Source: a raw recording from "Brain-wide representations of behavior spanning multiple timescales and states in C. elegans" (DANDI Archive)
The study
The authors record calcium in neurons across the head of freely crawling adult C. elegans while measuring locomotion and feeding with a separate camera, and ask how neurons represent behaviour, over which timescales, and how this depends on the animal's state.

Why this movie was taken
It is one of many recordings, not chosen for what it shows. Young adult, NeuroPAL strain SWF702, no stimulus. Spots are neuronal nuclei, not identified here. Left: GCaMP (brighter with calcium) as recorded, turning with the head. Top right: the same, centred and rotated to hold the head roughly still. Bottom right: calcium-insensitive red nuclear markers, aligned alike; changes shared by both right panels are motion or focus. 100 volumes (381-480 of 1600), about 0.6 s apart, 0 to 59.58 s; 0.36 µm per pixel. Maximum projection over depth (first 2 of 80 planes omitted), lightly smoothed, fixed contrast, no bleaching correction; nuclei at different depths overlap and fast movement smears them. The picture may be rotated or mirrored. Reversals (backward crawling over 1 s), scored separately: 1.8-6.6, 15.1-22.3, 28.3-31.3, 36.7-43.9 and 48.1-56.0 s.

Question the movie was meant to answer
Does GCaMP brightness in head nuclei change over the minute, in which spots, and does any change relate to the direction of crawling?

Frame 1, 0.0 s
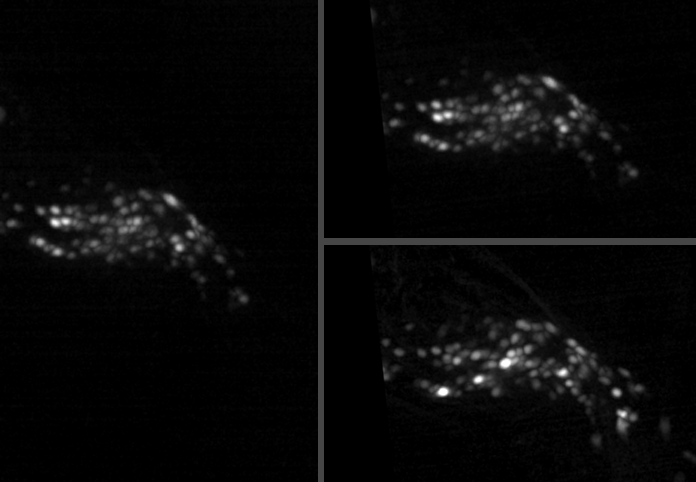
These are the head ganglia of a freely crawling adult *C. elegans*, a brain of roughly 150 or more neurons packed around the pharynx and the nerve ring, where most of their synapses lie. GCaMP reports nuclear calcium, which follows the slow, often graded depolarisation of most worm neurons with a lag. The red markers should ignore calcium and so reveal motion and focus. In other work, AVA, AVE and RIM rise during reversals, AVB, RIB and RME favour forward crawling, and other head neurons follow bending or feeding. The recording asks whether such coordinated switches appear as this animal repeatedly changes direction.

Just now the worm is not reversing, since the scored reversal begins at 1.8 s, and its head is sharply bent, with the chain of nuclei curving from the dense central ganglia into a sparse, tapering end. GCaMP is brightest in a neighbouring pair and a separate row at the opposite end, in an elongated nucleus on the outer side of the bend, and in a small group on its inner side. The brightest red nuclei are mostly different ones, so red-marker abundance does not explain the pattern. Still, expression varies between neurons, so brightness in one frame cannot establish activity. I cannot securely assign the nose end or any cell identity.

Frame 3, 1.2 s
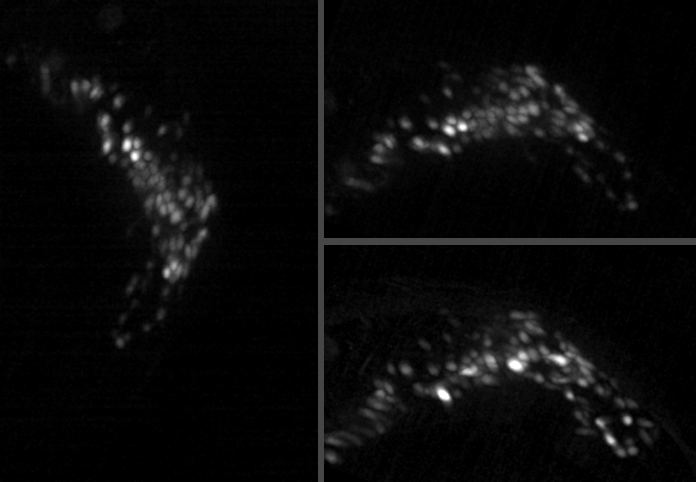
The worm has deepened its bend into a broad arch within 1.2 s while the whole head swings round, just before the scored reversal at 1.8 s. Body-wall muscle shortening on the inner side while the opposite side relaxes, driven by head motor neurons such as SMD and RMD in other work, probably produces this. The ganglia are soft enough to fold with the body, so the central nuclei crowd and shift past one another, and a further chain of nuclei comes into view at the end opposite the sparse taper.

The GCaMP-bright neighbouring pair stays bright throughout, as does the small group on the inner side, so neither shows a clear switch before the reversal. The elongated outer nucleus looks dimmer by 0.6 s without an equally obvious red loss, a possible calcium fall; crowding and changing overlap make this uncertain. By 1.2 s many nuclei are stretched in both channels, which is motion rather than calcium.

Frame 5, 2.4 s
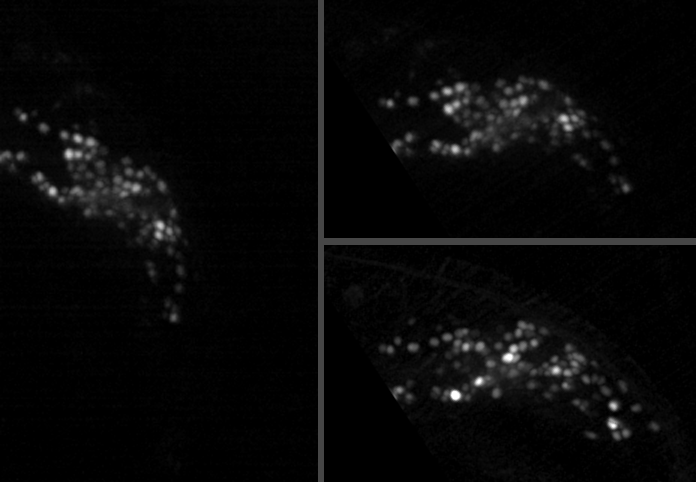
The worm has begun the scored reversal. Its nuclei, stretched at 1.2 s, are round in both channels by 1.8 s, so head motion slowed around the switch. The ganglia then move away from the sparse taper along the body axis, which tentatively makes the taper the nose, though stage tracking could add to this shift. The bend also eases, and the crowded chain opens into two diverging rows. Roll or unfolding could expose such a gap, probably where the pharynx lies.

The GCaMP-bright pair is still strong at 1.8 s, but by 2.4 s at least one member has dimmed, with no comparable general loss in red. This could be calcium falling as a forward-associated neuron switches off, but overlap may also have changed. A few nuclei in the cluster near the taper stand out more sharply, which may partly reflect reduced smear. There is no ganglion-wide surge, as expected if only a minority of neurons encode reversal, and slow nuclear calcium may still lag.

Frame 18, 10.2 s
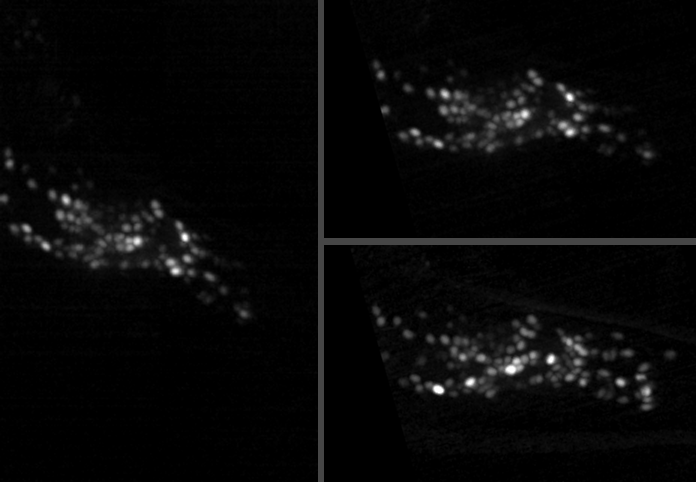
The worm completes its reversal and resumes forward crawling, scored from 6.6 s, while its head keeps bending. The head stays curved toward the same side through the switch, deepening the arch at 4.8 and again by 7.8 s, then largely straightens by 10.2 s. Bending is therefore not simply tied to crawling direction. A thin file of nuclei trails from one side of the ganglia at 4.8 and 9.0 s, probably the retrovesicular ganglion and ventral cord, which strengthens the taper as nose and suggests these bends are ventral.

The posterior pair keeps fading through the reversal: its brighter GCaMP member reaches about half its starting level by 3.6-6.0 s while red nearby holds steady, supporting the switch-off of a forward-associated neuron. A central pair brightens by about 60% between 2.4 and 5.4 s, more than its red, and stays raised at 9.6 s, so a reversal-related neuron would need slowly decaying calcium. A faint ventral nucleus also gains on its own red marker during the reversal, from about 0.6 to 1.0. A nucleus within the anterior cluster brightens too, peaking at 4.8 s. Another on the presumed dorsal side of that cluster stands out at 7.8 and 10.2 s; head-bend coupling or overlap could explain it.

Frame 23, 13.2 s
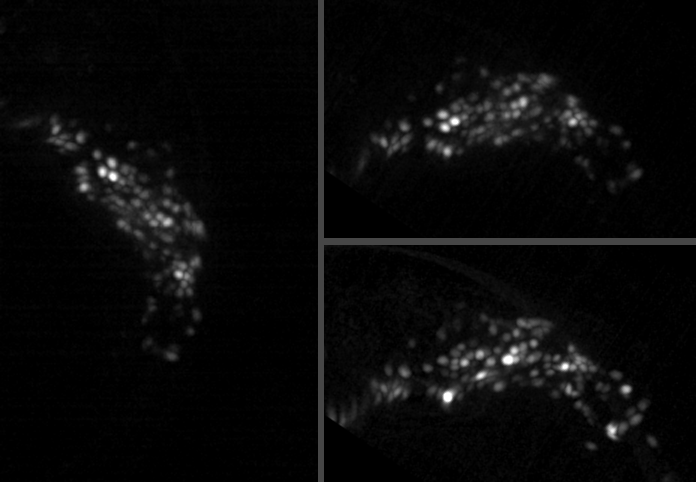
The worm is still crawling forward, and it throws its head into a deep bend toward the presumed ventral side. The nearly straight head swings the opposite way through 11.4 s, its nuclei smear in both channels by 12.0 s, and they are round again at 12.6 s with the nose region folded over. Most of the turn therefore takes about a second, probably through ventral neck-muscle contraction with dorsal relaxation. The separated posterior rows close up, and more posterior nuclei come into view.

A neighbouring posterior pair becomes the brightest GCaMP feature at 12.6 and 13.2 s without a matching red gain, a possible calcium rise. If these are the pair seen at the start, they are bright in forward crawling on both occasions, though also in a deep bend, so bending and overlap remain alternatives. The dorsal anterior nucleus loses its prominence while forward crawling continues, weakening a simple forward association and favouring bend coupling or overlap. The central pair has dimmed by about a quarter since 9.6 s, more than its red, and the ventral nucleus has slipped back towards its starting level. Both fits a reversal-related signal that decays over several seconds, although this turn may contribute.

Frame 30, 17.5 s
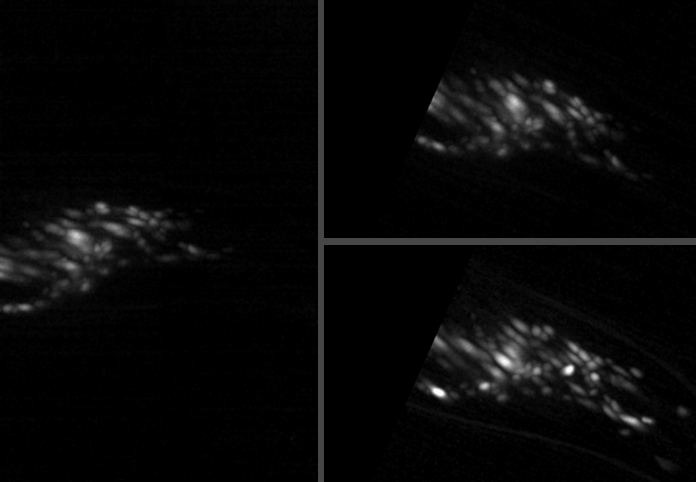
The worm switches from forward crawling to its second scored reversal at 15.1 s. The deep ventral bend eases through 14.4 s, exposing a file of nuclei continuous with the ventral row, which supports its reading as the retrovesicular ganglion and ventral cord. From 15.6 to 16.9 s the nose swings round and the ganglia retreat toward the body, strengthening the nose assignment. Ventral and dorsal posterior rows are already separating before the reversal, so this gap depends on posture or roll rather than reversal itself.

The GCaMP-bright posterior pair stays prominent across the switch to 16.2 s, arguing against an immediate forward-neuron switch-off. It is less dominant by 16.9 s, while a central nucleus stands out more. This may be a delayed calcium fall beside a reversal-related rise, but overlap is changing too. By 17.5 s the posterior ganglia are leaving the field and both channels are smeared, so the central bright patch, with a red counterpart nearby, cannot be read as calcium.

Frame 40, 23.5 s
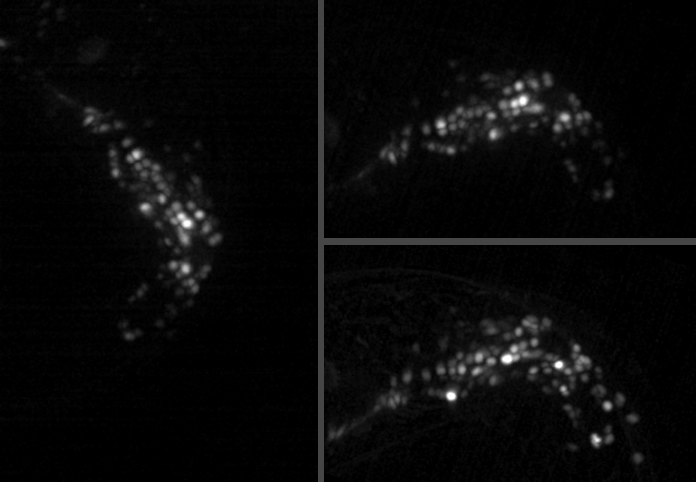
The worm sustains its second reversal to 22.3 s, then returns to forward crawling with a sharp ventral bend. The nose region sweeps fast at the switch, smearing at 22.3 s while central and posterior nuclei stay rounder, and by 23.5 s it is folded over, the head's axis having swung by about 85°. In other work reversals often end in ventral turns, with RIV and SMD head motor neurons implicated (PMC3614513); a similar circuit probably acts here.

A neighbouring central pair becomes the leading GCaMP feature from 18.1 s, strongest around 19.9-22.9 s, and outshines the posterior pair, which has faded since reversal onset. Red shows no matching gain, so this is a good candidate for a reversal-related calcium rise, perhaps in AVA, AVE or RIM-like neurons. It reaches the top of the display range here, hiding further change in its core. A ventral nucleus switches on as well: its GCaMP relative to its own red marker more than doubles, from about 0.8 at 16.9 s to 1.8 at 19.3 s, and holds near 1.9 to 21.7 s. Its apparent fading late in the reversal is shared by its red marker, so that is focus or depth, and its calcium stays high to the end.

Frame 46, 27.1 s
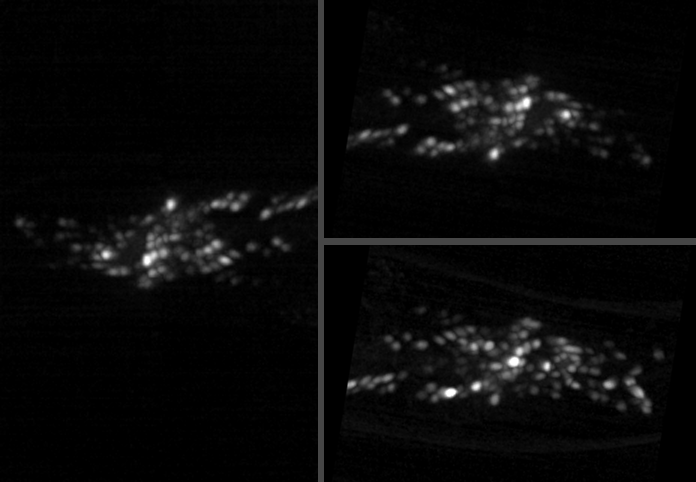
The worm crawls forward out of its second reversal by holding the ventral bend while the body follows round behind it. By 26.5 s the head's long axis has swung through well over 90°, and by 27.1 s the bend has largely relaxed. This resembles the reorienting turns that follow reversals in other work, though only the head is visible. The ventral and dorsal posterior rows separate again as the head straightens, now during forward crawling, confirming that this gap reflects posture or roll.

The central pair is still bright almost 5 s after the reversal ended, but it sits at the top of the display range, so constancy cannot be inferred. Its saturated core has shrunk to less than half its size at 22.3 s, as a slow decay would produce. An anterior nucleus becomes more prominent from 24.1 s and is about half as bright again by 26.5 s without a matching red gain, possibly a forward- or turn-associated rise. A ventral nucleus stands out sharply at 27.1 s, but so does its red marker: relative to red it has declined from about 1.8 to 1.3-1.5 since 23.5 s. The unfolding has uncovered it, while its calcium decays during forward crawling.

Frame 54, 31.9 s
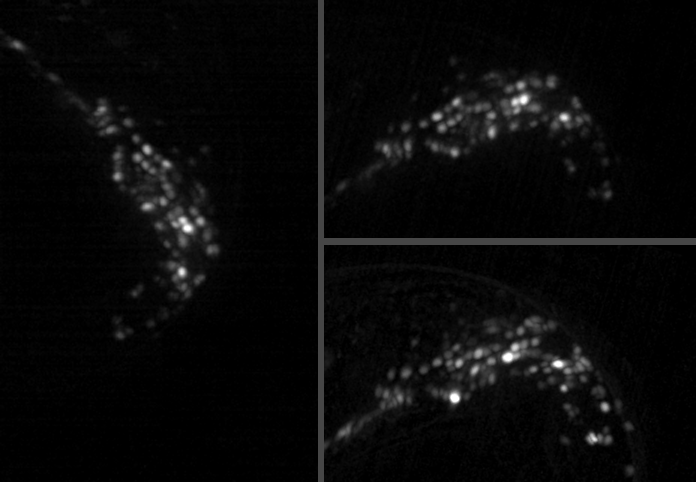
The worm makes a short third reversal (28.3-31.3 s), its head curved ventrally throughout. While backing, the head's long axis swings by about 145° toward dorsal in 2.4 s, from 28.3 to 30.7 s, undoing most of the turn made after the previous reversal; the animal is probably retracing its own curved track. It then swings back ventrally by about 65° and emerges with the nose hooked more tightly ventrally, again linking a reversal's end to ventral neck drive. Nuclei smear in both channels at 27.7 s, when the head is displaced quickly with little rotation. The posterior ganglia have partly left the field by 30.1 s, as expected when the head backs up.

The central pair stays at the top of the display range, so this brief reversal cannot test it well. The anterior nucleus stays fairly bright through the reversal, which weakens my forward-associated reading. The ventral nucleus is bright through 30.1 s and dimmer by 31.3-31.9 s, but its red marker falls nearly as much: its GCaMP relative to red moves only between about 1.5 and 1.7. Three seconds of backing therefore produces little further calcium change in it, and most of the visible dimming is focus or depth.

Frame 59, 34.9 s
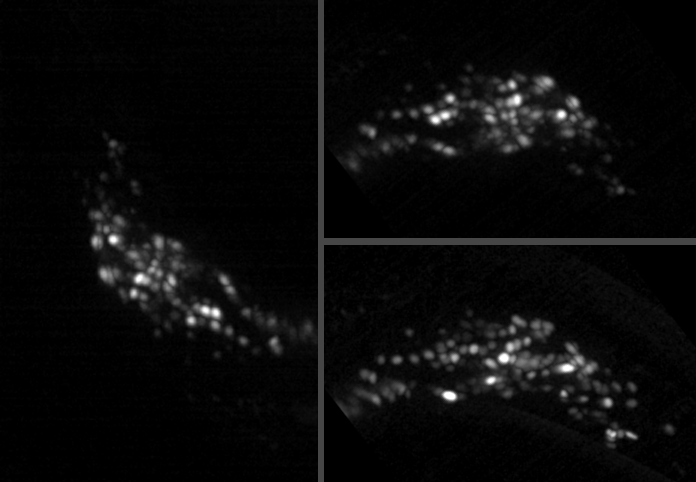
The worm crawls forward out of its third reversal with a large reorienting turn: the head's long axis swings ventrally through about 145° in 3 s, while the ventral hook persists and opens only by 34.9 s. Posterior nuclei smear in both channels at 33.1 s, as the neck is swept round. This is a second post-reversal ventral turn, larger than the one after 22.3 s over the same time and resembling the omega turns known from other work, though the rest of the body is out of view.

The posterior pair brightens from 33.7 s, doubles by 34.9 s and rivals the central pair, without a matching red gain. If this is the pair that rose at 12.6 s and faded during the first and second reversals, it is again rising during forward crawling, about 3 s after a reversal, now as the bend relaxes. This weakens the deep-bend explanation and strengthens a forward-associated one, although the rows are also separating, which may reduce or change overlap. The anterior nucleus also brightens by about half between 32.5 and 34.9 s, so a forward or turn association becomes plausible again. The central pair remains near the top of the display range, slightly less so than in the reversal.

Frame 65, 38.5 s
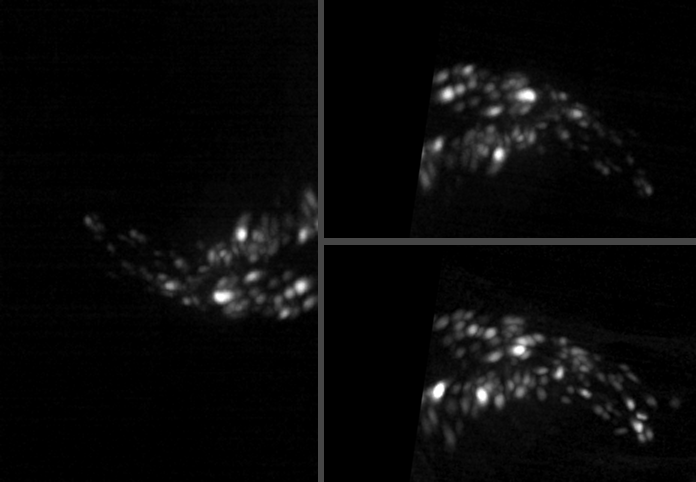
The worm crawls forward until its fourth reversal begins at 36.7 s. Its nose hooks ventrally at that switch, then the bend eases as the ganglia retreat and the head swings by nearly 80° toward dorsal; by 38.5 s the most posterior ganglia have left the field. A separate file of nuclei passes ahead of the nose at 36.1-36.7 s. It is probably this worm's own ventral cord or tail brought close by the preceding turn, which would support the omega-turn reading.

The ventral nucleus, if it is the same cell, stands out in GCaMP at 37.9-38.5 s, 1-2 s into the reversal. Unfolding accounts for part of this, since its red marker also strengthens, but relative to red it rises from about 1.2 to 1.6, having decayed through the preceding forward crawl, so a reversal-related rise is likely. The posterior pair stays bright past onset, again excluding an immediate forward-neuron switch-off. The anterior nucleus falls by about half between 37.3 and 38.5 s, more than red in its cluster, a probable calcium fall. The central pair's saturated core, small just before onset, spreads several-fold by 38.5 s, which suggests a rise there too, although smear contributes.

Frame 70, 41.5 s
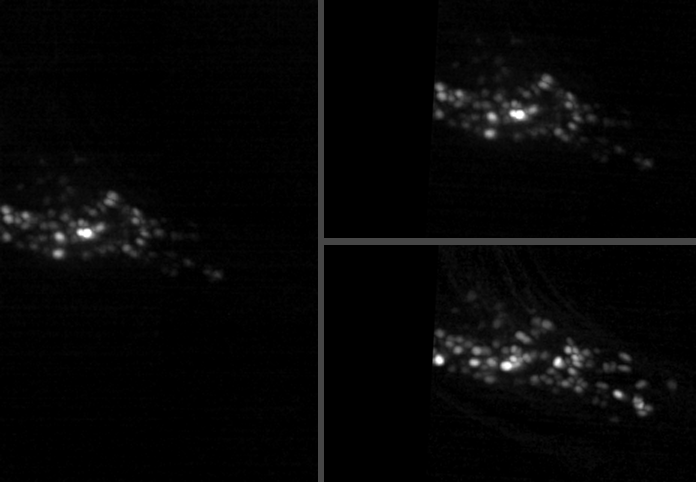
The worm keeps reversing and backs its head around a curve. The head's long axis swings towards dorsal by about 180° within 2.4 s, to 40.9 s, as the ventral bend eases until the head is nearly straight by 41.5 s. This is opposite to the ventral turn after the third reversal, so the animal is probably retracing its own curved track, not making a new steering turn. The ventral and dorsal rows close as the head straightens, and the most posterior nuclei leave the field again.

The ventral nucleus looks dimmer by 40.9 s, but its red marker fades with it: relative to red, its GCaMP keeps climbing, from about 1.6 at 38.5 s to about 2.1 by 41.5 s. A calcium signal that builds while the worm backs fits this better than a brief transient, and the dimming is focus or roll. The central GCaMP pair stays at the top of the display range with a saturated core larger than before the reversal, consistent with the same trend. The anterior nucleus falls further, to about half its 38.5 s level by 41.5 s, and the posterior pair also falls by about half. Red around each is not reduced, so both fit neurons that quieten in reversals.

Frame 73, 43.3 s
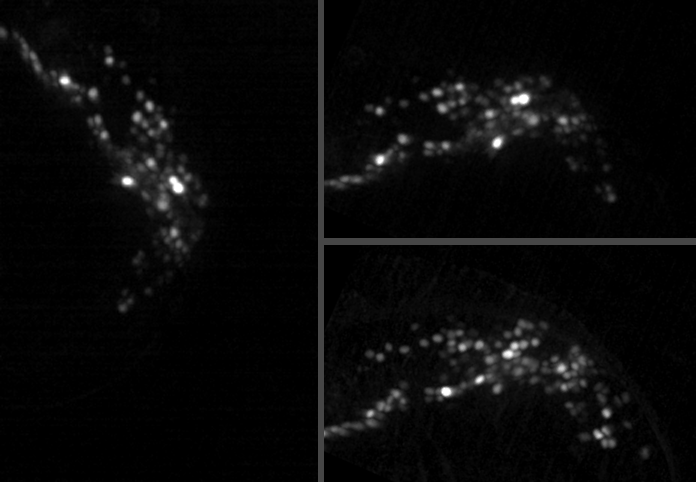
The worm is still in its fourth reversal but bends its head ventrally again before the scored end at 43.9 s. The straight head swings round quickly, by about 65° to 42.7 s, and the nose hooks toward the ventral cord side by 42.7-43.3 s, so this ventral drive begins during backward crawling, not at the switch. It probably reflects ventral neck motor neurons preparing the post-reversal turn, although ordinary bending during reversal remains possible.

The ventral nucleus, if it is the same cell, rivals the central pair by 42.7 s. Its red marker recovers too, so most of this brightening is the cell returning to view; relative to red its GCaMP was already about 2.1 in the straight head and stays at about 2 or higher. Its calcium is therefore high late in the reversal whether the head is straight or bent, which argues against simple bend coupling. The central pair stays at the top of the display range, and the anterior nucleus and posterior pair remain dim. A GCaMP-bright nucleus in the ventral file behind the head is also clear, perhaps a retrovesicular or cord motor neuron, but this region was largely out of view at 41.5 s, so no rise can be claimed.

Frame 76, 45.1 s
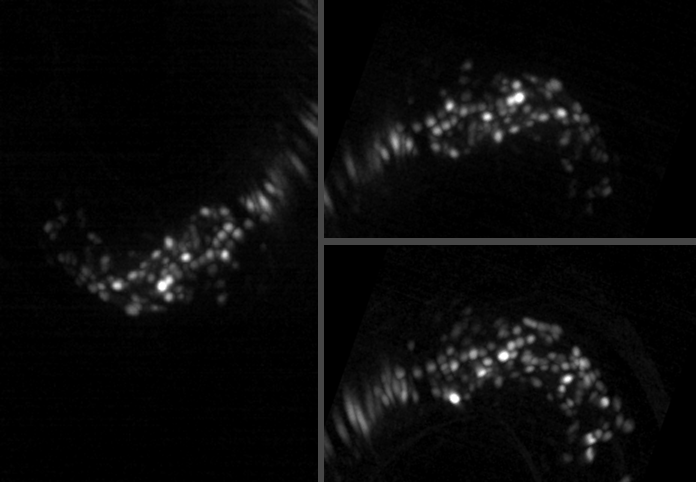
The worm ends its fourth reversal at 43.9 s and goes straight into another ventral turn. The head's long axis swings by roughly 90° toward the ventral side by 45.1 s while the nose stays hooked ventrally. The ventral drive begun during backing therefore carries through the switch, supporting preparation for the turn. Neck and ventral-cord nuclei smear in both channels while head nuclei are mostly round again by 44.5 s, as expected if the neck sweeps sideways relative to the tracked head.

The ventral nucleus is bright through 43.9 s and dimmer by 44.5 s, but that first step is shared by its red marker: relative to red it is still about 2.2-2.3 at 44.5 s and slips to 1.9 only at 45.1 s. Its calcium thus outlasts the reversal by about a second and may then begin to fall while the ventral bend persists, which favours reversal over bend coding. The central pair stays at the top of the display range across the switch. The anterior nucleus, resolved from its red-bright neighbour, doubles between 43.3 and 45.1 s while red in its cluster does not increase, so its calcium probably recovers at once as backing ends, with forward crawling or turning.

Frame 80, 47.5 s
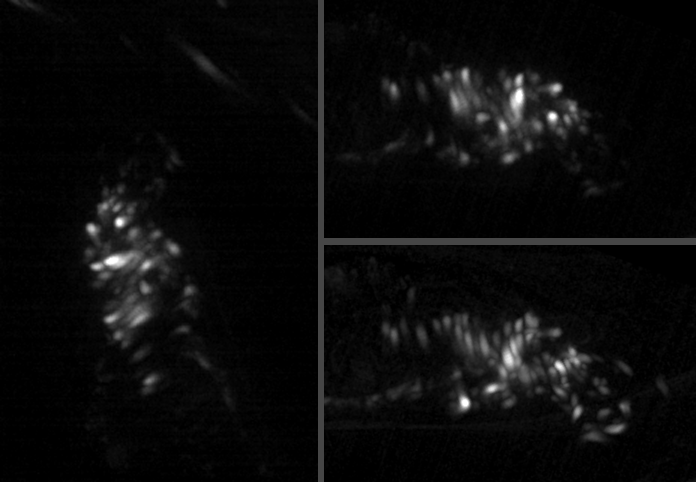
The worm completes its post-reversal turn by crawling forward through a sustained ventral bend, and the head's long axis swings by a further 110° or so to 46.9 s. A spaced file of nuclei then passes ahead of the nose from 46.3 s. It is probably the worm's own ventral cord or tail, as at 36 s, again supporting an omega turn. The neck then sweeps sideways by 47.5 s, smearing central and posterior nuclei in both channels. The ventral and dorsal rows separate just before the fifth reversal at 48.1 s, so unbending or roll precedes the scored switch, as before the second.

The ventral nucleus declines during this forward crawl, from about 1.9 to 1.5 relative to its red by 46.3 s, fitting reversal association. The posterior pair brightens again to 46.3-46.9 s, about 3 s after the reversal ended, as it did at 34 s, which strengthens a forward association. The anterior nucleus climbs further and at 46.9 s looks distinct from its red-bright neighbour, so a turn- or forward-associated signal is now well supported. The central pair remains at the top of the display range, so a decline there could be hidden. A ventral spot stands out at 47.5 s, before reversal onset, but unfolding could have uncovered it.

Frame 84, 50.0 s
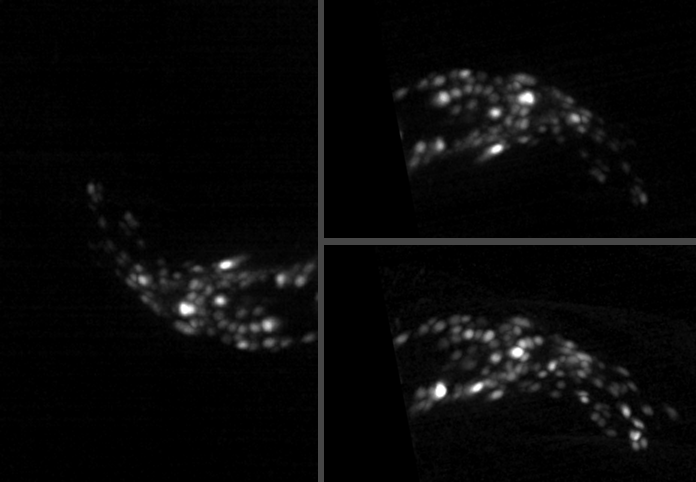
The worm backs into its fifth reversal from 48.1 s with the head held in a smooth ventral arch. The nose opens from its tight hook as the neck swings round, and the ventral cord and most posterior nuclei leave the field by 50.0 s. The ventral and dorsal rows are already separated at onset.

The ventral nucleus is only moderately bright at 48.7 s, then brightens clearly by 49.3-50.0 s. Its red marker strengthens almost as much, however, so relative to red it moves only from about 1.6 to 1.7: most of this change is the cell coming into focus, and any calcium rise in the first 2 s is small. The ventral spot at 47.5 s did not persist as a clear separate feature, so it was probably not a pre-reversal rise.

The anterior nucleus falls by more than a third between 48.7 and 50.0 s, as at 38.5 s, a probable delayed fall in a forward- or turn-associated neuron, though it stayed fairly bright through the short third reversal. The posterior pair is still bright, so again it does not switch off at onset. The central pair strengthens, its saturated core about twice as large as at onset, which repeats its behaviour at the start of the fourth reversal and suggests a reversal-related rise.

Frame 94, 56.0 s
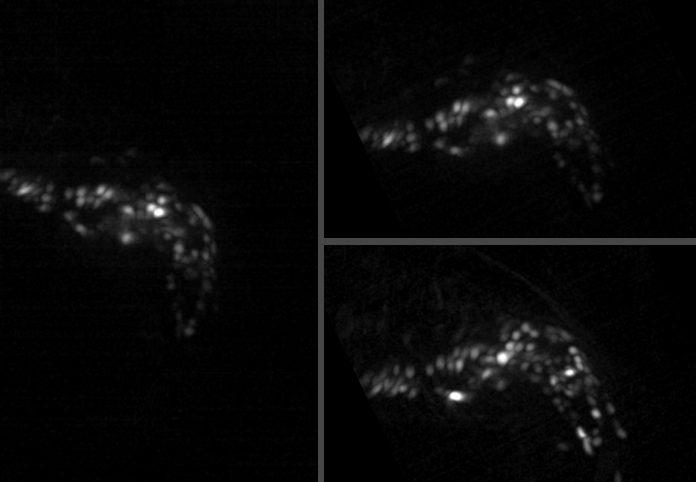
The worm sustains its longest scored reversal here (48.1-56.0 s), backing its head through roughly 180° toward dorsal by 53.0 s while it keeps a ventral arch. As in the fourth reversal, it is probably retracing its curved track. The neck jerks quickly around 54.2 s, smearing posterior nuclei in both channels, and by 56.0 s the nose hooks tightly ventral. This again starts the ventral drive by the reversal's end, probably preparing a turn.

The ventral nucleus is bright to 52.4 s, dims by 53.0 s and is faint and broad by 56.0 s, but its red marker falls by the same proportion. Relative to red its GCaMP climbs from about 1.7 to about 2.2 at 53.0 s and stays near 2, with 1.8 at the end. Its calcium is therefore sustained through the reversal, as in the fourth, and the fading is depth or focus. The central pair's saturated core is largest here, consistent with a rise that lasts as long as the backing. The anterior nucleus stays near its lowest level throughout, and the posterior pair falls to about half by 54.8-56.0 s without a comparable red loss. Both fit neurons that are quiet in long reversals.

